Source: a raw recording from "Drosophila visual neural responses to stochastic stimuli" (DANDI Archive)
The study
The authors alter ion channel expression in single cell types of the fly motion-detection circuit, and ask how the timing of excitatory and inhibitory inputs to the direction-selective T4 (light edges) and T5 (dark edges) cells relates to speed tuning.

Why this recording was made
It is one of many, not chosen for what it shows, and may be uneventful. By its label it is a genetic control: CT1 driver, no manipulation. A living female Drosophila was imaged by two-photon (930 nm) in the optic lobe; T4 and T5 express GCaMP6f, brighter as calcium rises. Left: fluorescence, fixed contrast. Right: dF/F against each pixel's 25th percentile in this clip, -69.9% (black) to +430.5% (white), dim pixels damped. 195 frames, 0 to 59.69 s, each averaging 4 raw frames (raw 1-780 of 12762; 13 Hz assumed, though a header says 3 Hz). Isolated bars were among the session's stimuli; what was shown here, and when, is not stored. Stored frames appear motion-corrected; 28 raw frames were moved back, so black margins and jumps are possible. Stripes or uniform flicker are probably stray stimulus light. Scale not recorded; orientation may be rotated or mirrored.

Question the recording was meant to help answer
How do T4 and T5 calcium signals behave during visual stimulation in a fly with an unmanipulated CT1, as a comparison for manipulated flies?

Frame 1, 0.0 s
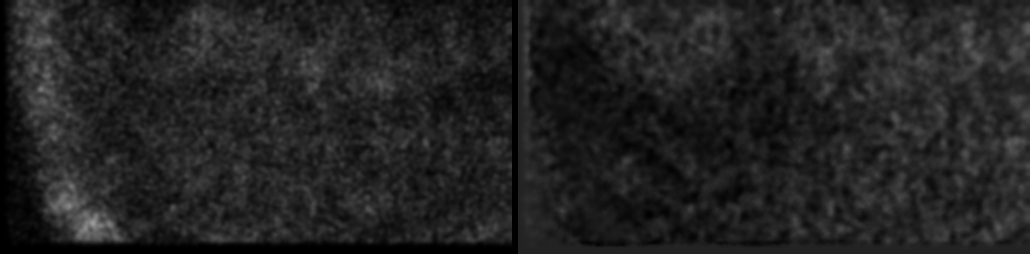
T4 and T5 cells, the fly's first strongly direction-selective neurons, are near their resting calcium level here. T4 dendrites collect light-edge signals in the medulla, and T5 dendrites collect dark-edge signals in the lobula. Both send axons to the lobula plate, where four layers each represent one direction of motion. From other work, each dendrite compares inputs from neighbouring points in visual space: fast excitation combines with slower, spatially offset inhibition, so motion in the preferred direction drives calcium entry while the opposite direction is suppressed. CT1, one giant amacrine-like cell per optic lobe, supplies GABA to both types through terminals that work almost independently in each column. Here CT1 is unmanipulated, so responses should reflect the normal timing of excitation and inhibition.

GCaMP6f fluorescence is faint across most of the tissue, and the dF/F map shows only weak, grainy variation with no distinct active terminals. The brighter curved band at the tissue margin is not raised in dF/F, so it more likely reflects dense labelled processes, higher resting calcium or autofluorescence than a response. It may be the edge of a neuropil, but this frame cannot assign layers or separate T4 from T5.

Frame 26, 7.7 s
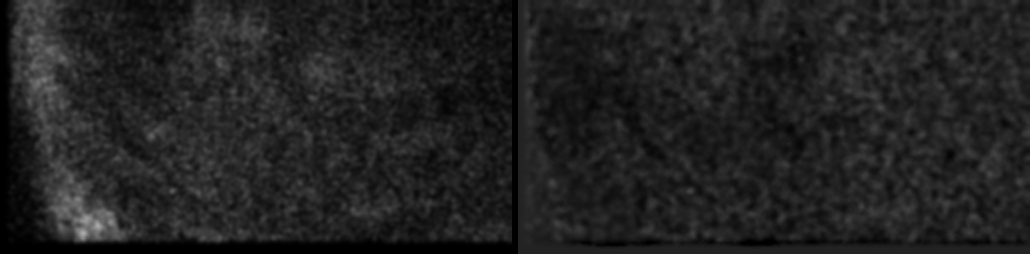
T4 and T5 cells stay close to resting calcium through these 7.7 s, apart from one small process at the far, lower part of the field. This short, slanted process stands above its surroundings for the first second and a half, is clearest at 1.5 s, and is no longer distinct from its surroundings by 1.8 s, as a brief calcium rise in one branch would.

Elsewhere the trend is a slight settling: dF/F away from the marginal band is faintly patchy for the first second or two, then becomes lower and more even. That could be the tail of earlier activity, with calcium being pumped out and GCaMP6f releasing its calcium. A small part may be falling stray light, because the dimmest tissue fades too; early photobleaching would not explain the marginal band, which first brightens until about 3 s and then dims by roughly a quarter.

Quiet cells do not tell us that CT1 inhibition is holding them down. T4 and T5 have little baseline activity without motion or a local light change, so probably no effective stimulus reached the receptive fields imaged here, though the stimulus record is missing.

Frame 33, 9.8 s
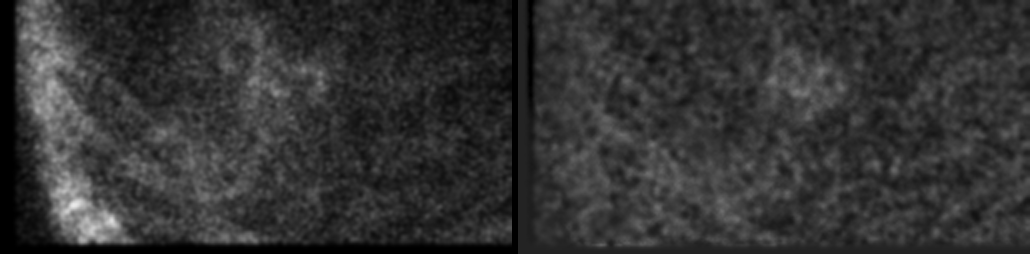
T4/T5 processes are probably beginning a calcium response in several places, the first clear candidate so far. A small site deep to the marginal band flickers at 8.3 s. At 8.6 to 9.2 s fine strands at the lower far corner of the field light up, and by 9.5 s a hooked, branching process deep to the band stands out in fluorescence and dF/F, becoming more diffuse at 9.8 s. If this is activity, excitatory input has depolarised a few cells enough to open voltage-gated calcium channels, and rises within a few hundred milliseconds suit GCaMP6f.

From about 8.3 s the marginal band also brightens, and arcs parallel to it become visible, possibly strata of a layered neuropil. The brain is displaced only slightly in these frames, so labelled cells warming up together explain this at least as well as a depth change, though sharper arcs leave focus open. Four other flies of the dataset brighten in the same window, which points to the stimulus.

A small, even rise also appears beyond the brain edge, so part of the broad dF/F is stray light from a display that is probably getting brighter.

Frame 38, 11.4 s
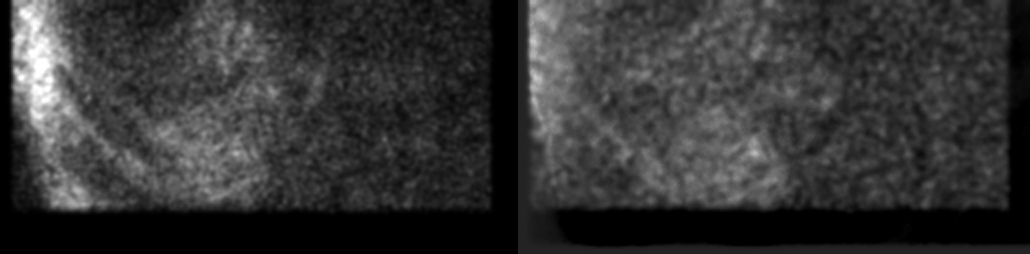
A broader population of T4/T5 processes may now be entering a calcium response, although the brain is still moving. At 11.4 s, within one stored frame (about 0.3 s), a wide patch deep to the marginal band brightens in both fluorescence and dF/F, together with the upper stretch of the band. The lower band changes much less, so uniform stray light is a poor explanation. Many neighbouring columns receiving excitation at once could produce this, but so could a depth shift, because the inner arc sharpens in the same frame.

The hooked process stays visible until 10.8 s, keeping its shape as the image jumps, then fades at 11.1 s before the broad rise. Sideways displacement alone therefore does not explain it. Sustained input to a few cells could, since GCaMP6f decays within a fraction of a second once calcium falls; so could a process drifting into and out of focus.

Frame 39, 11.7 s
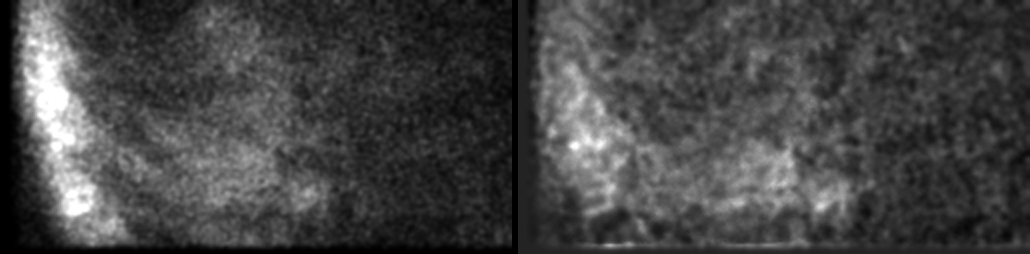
T4/T5 cells now carry the response onward along the marginal band and into the deeper field. The band's brightest part, in its upper stretch at 11.4 s, has moved to its middle by 11.7 s, while the upper end dims and the lower stretch begins to rise steeply. A local change that travels along the band in order is what neighbouring cells excited in turn would give; a change of depth would more likely alter them together. The brain is displaced slightly in this frame, so some movement contributes, especially where the bright band overlaps dimmer baseline tissue in dF/F.

The wide patch deep to the band persists, and a small spot beyond its deep edge is now bright in both fluorescence and dF/F. A second frame of signal makes a single-frame flash of light unlikely; a few columns still receiving excitation could sustain it.

The band now contains rounded bright profiles, one with a darker centre. These could be cell bodies with GCaMP6f excluded from the nucleus, so part of the band may be a T4/T5 soma layer rather than neuropil, though clustered terminals remain possible.

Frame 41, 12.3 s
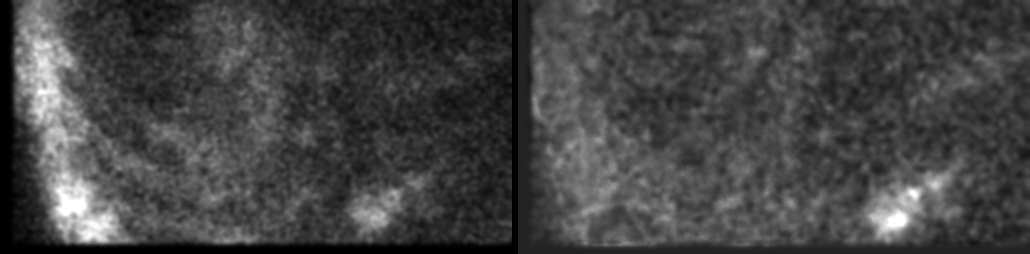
T4/T5 processes now give the most convincing calcium response so far, and it passes from one group to the next. As the wide patch fades by 12.0 s, the spot at its deep edge persists and a second lights up beside it, farther from the marginal band. By 12.3 s the first has faded, while the second has grown into an oblique, beaded streak that dominates dF/F at about five times its resting brightness. Because both groups are visible together at 12.0 s, this is a handover rather than one structure being displaced. The brain stays still to within a fraction of a process's width from 12.0 to 12.3 s, so movement explains this step poorly.

The lowest part of the marginal band also reaches its peak at 12.0 s, after the middle and upper parts, so the signal there has run along the band in the same order.

T4/T5 processes are arranged retinotopically, so a bar or edge crossing the eye would probably excite neighbouring columns in this order; the beads could be axon terminals or dendritic branches. The quick fading suits calcium clearance and GCaMP6f's fast decay.

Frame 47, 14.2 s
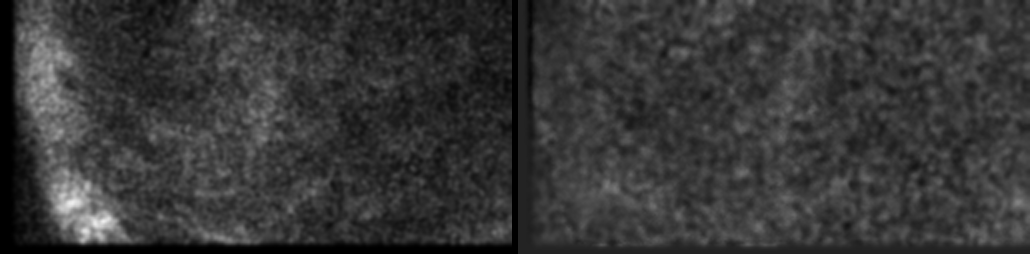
T4/T5 processes complete the handover and then return to rest, with activity passing in sequence away from the marginal band. The oblique streak gives way at 12.6 s to a farther group of short upright processes joined at a bright base. By 12.9 s the strongest signal is farther still, and at 13.2 s only a faint patch remains at the edge of the imaged field. Each site is bright for only one or two stored frames, as expected if excitation reaches each column briefly and GCaMP6f decays once calcium is cleared.

The repeated step in one direction while the brain stays nearly still strengthens the idea of a bar or edge sweeping across retinotopic columns. The upright processes may be neighbouring columnar arbors, either dendrites or terminals. One pass cannot show direction selectivity or the contribution of CT1.

The marginal band dims in place, losing half of its peak rise in about a second and the rest more slowly. Slower calcium clearance would suit cell bodies or other large compartments, although some refocusing is not excluded. The even signal beyond the brain edge stays raised, so stray light from a bright display probably lifts the whole dF/F map a little.

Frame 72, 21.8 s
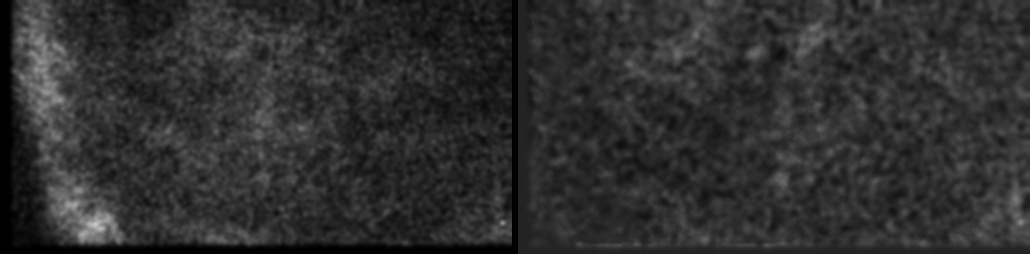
No travelling T4/T5 sequence returns in these 7.6 s, but some cells probably hold a modestly raised calcium signal. A patch at the deep edge of the middle field keeps well above its level before 8 s, and at 20.3 s it resolves briefly into an angled process in both fluorescence and dF/F. Excitation that continues weakly in a few columns would explain this better than dense labelling alone, though a small lasting change of depth is possible. From about 20 s the middle field near its upper edge also begins to brighten faintly in dF/F.

The marginal band dims gradually while its two rounded, bright clumps at the lower end remain recognisable. This looks like the slow tail of the earlier rise, with some focal drift or bleaching possible.

The dark area beyond the brain edge and the dimmest tissue stay evenly raised until about 20 s and then start to fall. Such a uniform plateau is stray light, probably from a display that stayed bright, and it accounts for much of the general lift in dF/F. If a bar or edge caused the earlier sequence, these columns then met no new moving border; nothing here shows what CT1 contributes.

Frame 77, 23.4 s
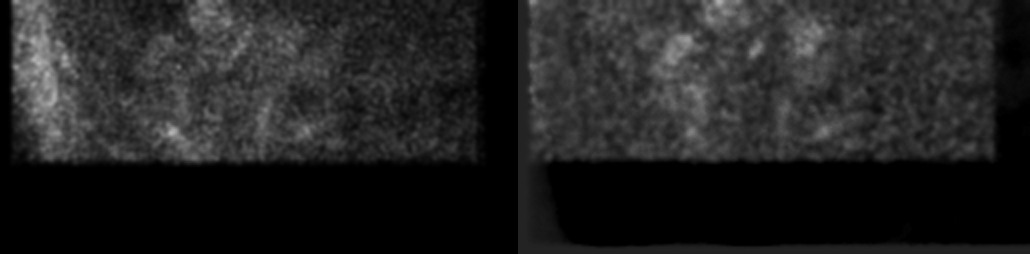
Several separate groups of T4/T5 processes begin a modest calcium rise, mostly midway between the marginal band and the far edge. A thin oblique streak appears at 22.2 s, and by 22.5 s it is a brighter patch, joined by others nearer the upper edge. The marginal band barely moves through 22.8 s, so excitation reaching several columns probably explains this better than displacement, though a small depth change is possible.

Unlike the earlier handover, these groups overlap for about a second. By 23.4 s processes closer to the band also brighten, including a compact spot. Longer or repeated input to several columns could do this, but no clear sweep direction emerges. The even stray light is lower than at 20 s, so a brightening display does not explain the rise; cells responding to a darkening scene are one possibility.

The brain moves strongly from 23.1 s, and motion correction leaves the lower field empty, so the rounded clumps there are out of view rather than silent. The middle patches keep their positions, but the newest brightening could reflect a depth shift.

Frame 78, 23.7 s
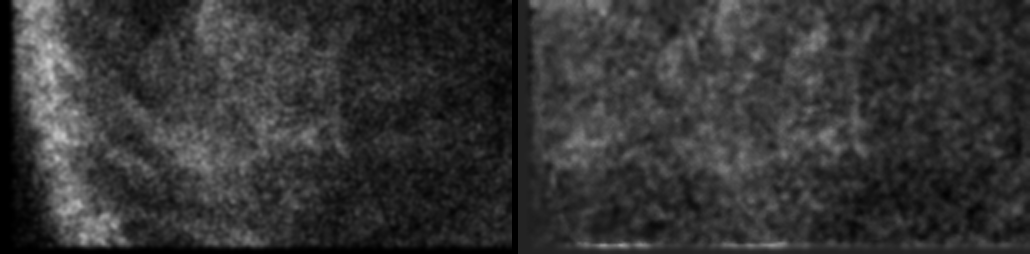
The T4/T5 response changes from sharp local peaks to a broad rise across the middle field and marginal band. The compact spot near the band and the brightest middle patches fade within about 0.3 s, as calcium clearance and GCaMP6f decay allow, although averaging raw frames during movement would also blur small processes.

Most of the band rises together at 23.7 s, and arcs parallel to it reappear, as they did at 9 to 11 s. The brain has just been displaced, so a different optical section may contribute. A shared calcium rise is at least as likely, because the even stray light is not rising and four other flies of the dataset show responses within about two seconds of this time. The middle processes form a wide field ending at a thin upright process, beyond which the tissue is darker. This may be the border of a labelled neuropil or layer, since fluorescence shows it more clearly than dF/F does.

The lower band and its bright clumps are back in view, confirming that they had not gone silent.

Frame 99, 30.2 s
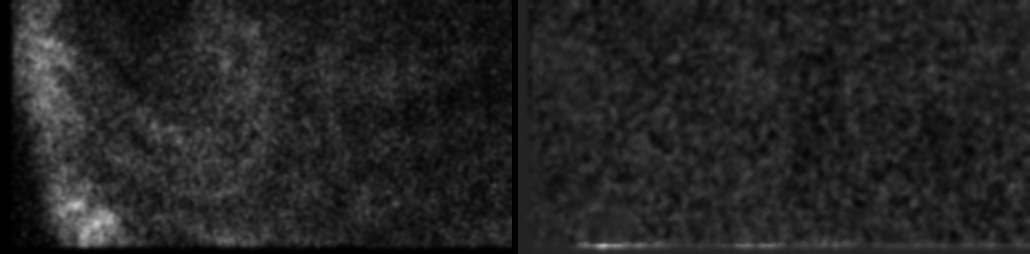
T4/T5 processes give a second travelling calcium response, again away from the marginal band, and then return to rest. Beyond the middle field a faint patch appears at 24.0 s and becomes a bright pair of spots at 24.3 s. At 24.6 s it is a streak reaching farther out; at 24.9 s the first site has faded and the signal is nearer the far edge; and at 25.2 s only a patch at that edge remains. This is the same lower strip and the same order as at 12 to 13 s, so a second bar or edge probably crossed the same columns. A small process at the deep lower edge of the middle field stays visible to 25.5 s.

The band and arcs brighten from 23.7 s and fade over several seconds, half of it in about two. GCaMP6f alone is faster, so slow calcium clearance in large compartments such as cell bodies, or some drift in depth, must contribute.

The even signal beyond the brain edge falls to a low plateau by about 26 s, so the display has probably darkened. If so, this sweep may have followed a dark edge, the kind T5 reports, but the cells are not identified. By 30.2 s the curved edge of the middle field remains in fluorescence but not in dF/F, supporting a structural border.

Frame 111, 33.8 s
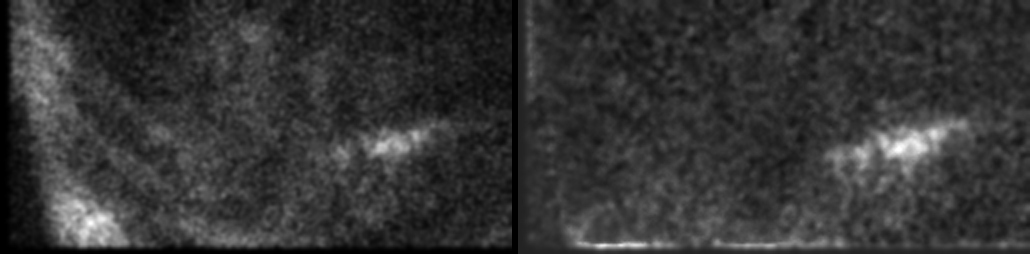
T4/T5 processes produce another clear travelling calcium response, this time moving toward the marginal band, opposite to the sequences at 12 to 13 s and 24 to 25 s. The tissue rests through 32.3 s. At 32.6 s two groups light up at the far edge of the field, one in the lower corner and one higher. By 33.2 s the upper one is an oblique, beaded streak, bright in both fluorescence and dF/F, and at 33.8 s its peak lies closer to the band while its far end has dimmed.

The displacement between these frames is tiny compared with the steps, so movement explains them poorly. A bar or edge crossing the eye the other way probably excites neighbouring columns in turn, with calcium clearance and GCaMP6f decay ending the signal behind it. The even signal beyond the brain edge starts to climb again, so the display is probably brightening.

The path runs through a strip parallel to the earlier one but nearer the upper edge, while the earlier strip responds only weakly. T4 and T5 subtypes tuned to front-to-back, back-to-front, upward and downward motion send axons to separate lobula plate layers (PMC5997761). Oppositely tuned cells in adjacent layers would give this pattern, though these frames cannot identify the layers or isolate CT1's contribution.

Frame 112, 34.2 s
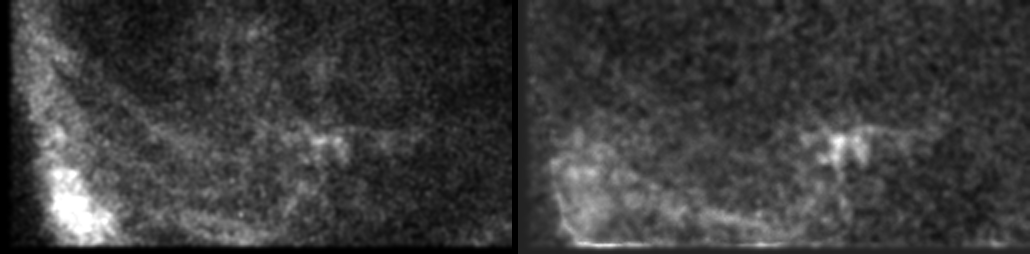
T4/T5 processes carry the travelling response one step closer to the marginal band, to the deep edge of the middle field. Two short, adjacent processes that were dim at 33.8 s are now the brightest deep signal in fluorescence and dF/F, while the former peak farther out has largely faded within about 0.3 s. Both processes keep nearly the same position while brightening, so this is a handover between cells or branches, as expected if excitation moves to the next columns and calcium is cleared behind it. They join a thin strand running back along the earlier streak, perhaps a shared neurite or neighbouring fibres with residual calcium, and resemble the upright, columnar arbors seen at 12.6 s.

The lower clumps of the band brighten strongly in the same frame, and dF/F rises along the arc that joins them to the deep field. The brain is displaced very little and the upper band hardly changes, so this is probably part of the response. At 12 s the lower clumps were the last part of the band to peak; here they lead, as expected if the order of activation is reversed. A small depth change could still add to it.

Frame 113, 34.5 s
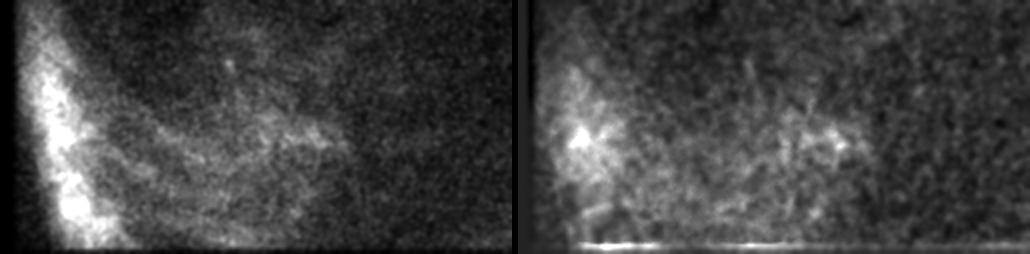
The travelling T4/T5 response now reaches the middle field and the middle of the marginal band. The processes at the deep edge of the middle field stay bright but lose their sharp outline, the strand behind them disappears, and weaker signal extends through neighbouring processes nearer the band. Excitation has probably moved inward while calcium is cleared behind it.

The strongest dF/F is in the middle of the band, directly above the lower clumps that led at 34.2 s, and the uppermost band is still only beginning to rise. That is one further step along the band, the reverse of the upper-to-lower order at 11.4 to 12.0 s. A wave that runs one way and later the other along the same structure is hard to obtain from a focal shift and suits neighbouring cells excited in turn.

The band does shift slightly inward in this frame, so displacement sharpens some edges in dF/F and a small depth change may add to the broad brightening of the middle field.

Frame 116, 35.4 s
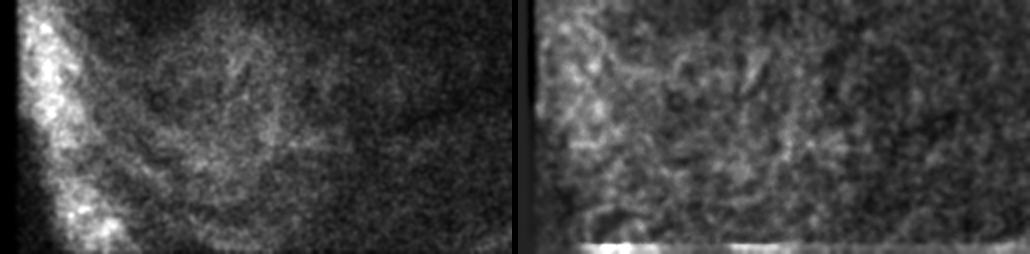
The T4/T5 wave reaches the upper end of the marginal band and then declines, but the processes at the deep edge of the middle field do not return to rest. The middle of the band is brightest by 34.8 s and its upper end by about 35.1 s, completing the order from lower to upper. The band then begins to dim, as expected when excitation has passed and calcium is being cleared.

At the deep edge of the middle field a small forked remnant is visible at 34.8 s. By 35.1 s it has lost part of its contrast against neighbouring tissue, yet it remains several times its level before the sweep. Either some excitation continues in these columns, or calcium is cleared slowly there; the blurring of its outline means that a small depth change may contribute.

The brain is displaced slightly through these frames. Thin lines and small spots in the band's dF/F, and a short oblique process in the middle field paired with a dark edge, are probably structures shifted from their baseline positions rather than new responses.

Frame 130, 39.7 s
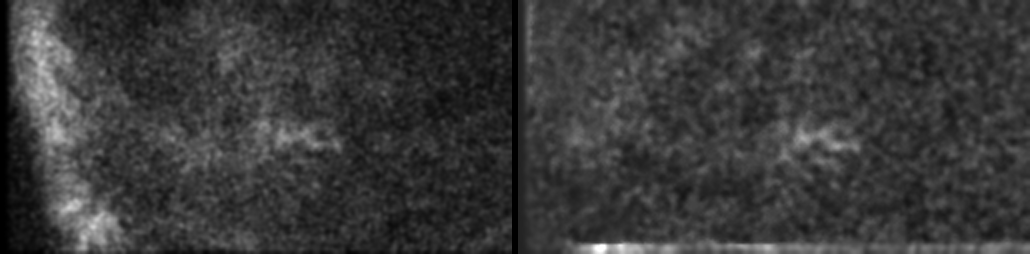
A small group of T4/T5 processes at the deep edge of the middle field holds a raised calcium signal at the site where the last sweep arrived. A thin zigzag there at 36.0 s becomes a brighter branched or looped process in both fluorescence and dF/F, and it is still present at 39.7 s. That lasts far longer than GCaMP6f decay, so calcium entry is probably sustained or repeated in a few columns, for example by light or a stimulus border staying within their receptive fields, or by spontaneous activity. No neighbouring group takes over, unlike the sweeps.

The arcs and marginal band lose brightness meanwhile, so a general brightening is excluded. The even signal beyond the brain edge has risen to a plateau like that at 12 to 20 s, so the display is probably bright; this stray light raises the whole map a little but cannot draw a branched process.

Two other small rises are visible. Strands at the lower far corner are brighter from about 36 to 38 s, and a compact spot in the inner edge of the band grows from 37.5 s, peaks near 39 s and fades by 40 s. Both may be local calcium rises or processes drifting through focus. None isolates CT1's contribution.

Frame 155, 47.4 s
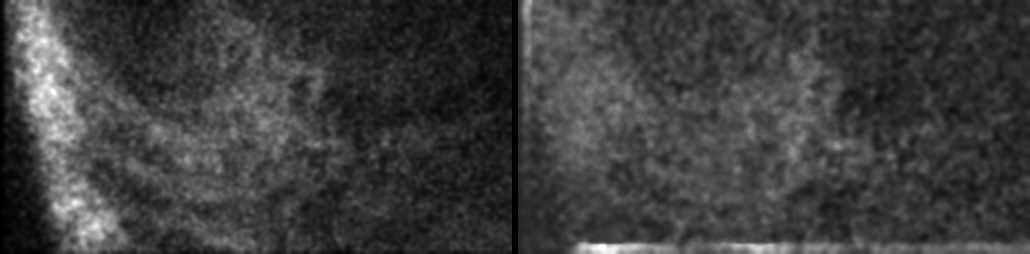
T4/T5 cells give a fourth travelling calcium response, moving toward the marginal band. The zigzag process keeps its position, outline and raised signal until the sweep arrives, about 12 s after the previous one reached the same site. Such persistence suits ongoing calcium entry in a few cells, better than a passing bar.

At 44.9 to 45.2 s a patch with an upright branch lights up at the lower far corner. At 45.5 s an oblique strand and a diffuse patch are active at the far edge; at 45.8 s the oblique streak is brightest nearer the middle field; at 46.2 s its peak, with short side branches, lies just beyond the zigzag; and at 46.5 s the brightest signal is at the zigzag itself. The steps follow the upper strip used at 33 s, so a bar or edge probably crossed the same columns in the same direction. The branches look like neighbouring columnar arbors.

The lower half of the band rises from 46.2 s and the upper half by about 47 s, the same order as at 34 s, while the arcs and middle field brighten. The brain shifts briefly at 46.2 s, so depth may add something. The even stray light falls from about 46.5 s, so the display is probably darkening; a dark edge, the kind T5 reports, would fit.

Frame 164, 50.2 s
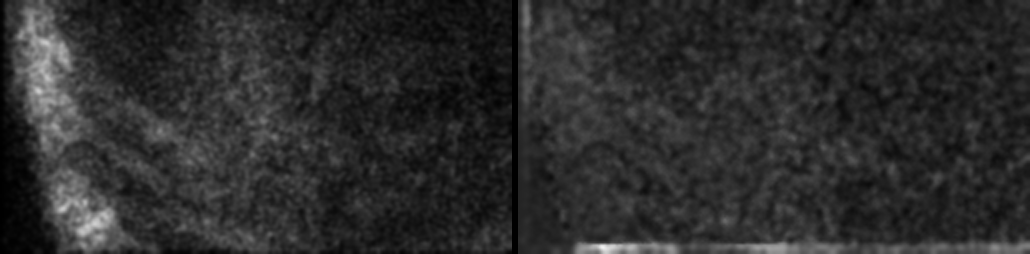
T4/T5 cells settle back to rest after the fourth sweep, and no new group of processes takes over. The processes at the deep edge of the middle field, raised since 34 s, lose most of their remaining contrast between 47.7 and 50 s, as expected if their sustained calcium entry has ended.

The broader dF/F over the middle field and marginal band also fades, losing about half of its rise in three seconds. That is slower than GCaMP6f decay alone. Slow calcium clearance in large compartments such as cell bodies could explain it, and focal drift may contribute, because a gap reopens in the band above the lower clumps by 50.2 s. The arcs remain visible in fluorescence while losing dF/F. Part of the general fall is not biological: the even signal beyond the brain edge drops over the same seconds, as stray light would if the display had darkened.

A thin upright process remains faintly visible near the former zigzag at 50.2 s without raised dF/F. If it belongs to the same cells, their prolonged calcium signal has ended, rather than the process simply leaving focus.

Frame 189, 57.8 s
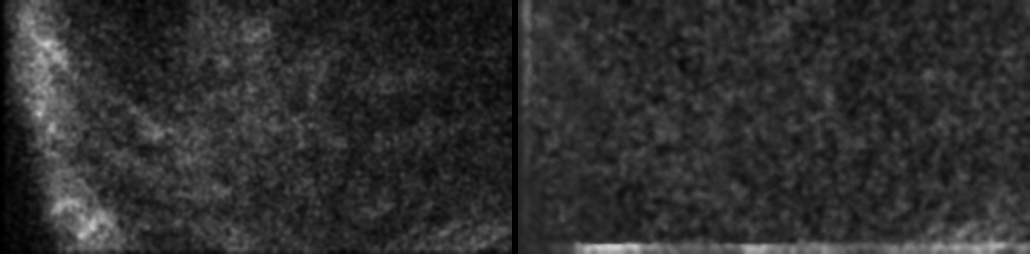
T4 and T5 processes stay near rest for most of these 7.6 s, then several begin to brighten from about 57 s. Fine oblique strands at the lower far corner, faint at 56.6 s, rise through 57.2 and 57.8 s in fluorescence and weakly in dF/F. This is the corner that brightened at 8.9 s and at the start of the 33 and 45 s sweeps, so excitation has probably reached its columns again. Three successive rising frames make a single-frame fluctuation unlikely, although the strands lie beside the motion-corrected border and a small depth change could help to show them.

The marginal band dims until 56.6 s and then recovers steadily by 57.8 s along most of its length, with the middle field. Bleaching would not reverse like this. Focal drift could, but four other flies of the dataset also begin to brighten within about two seconds of this time, so a shared stimulus is the more likely cause. The even signal beyond the brain edge starts to climb too, as it did at 8 and 32.5 s, so the display is probably brightening.

The lower clump now outlines a darker centre, and a similar ring appears in the band at 55.4 s. Both modestly support T4/T5 somata with dim nuclei, though looping processes could look alike.

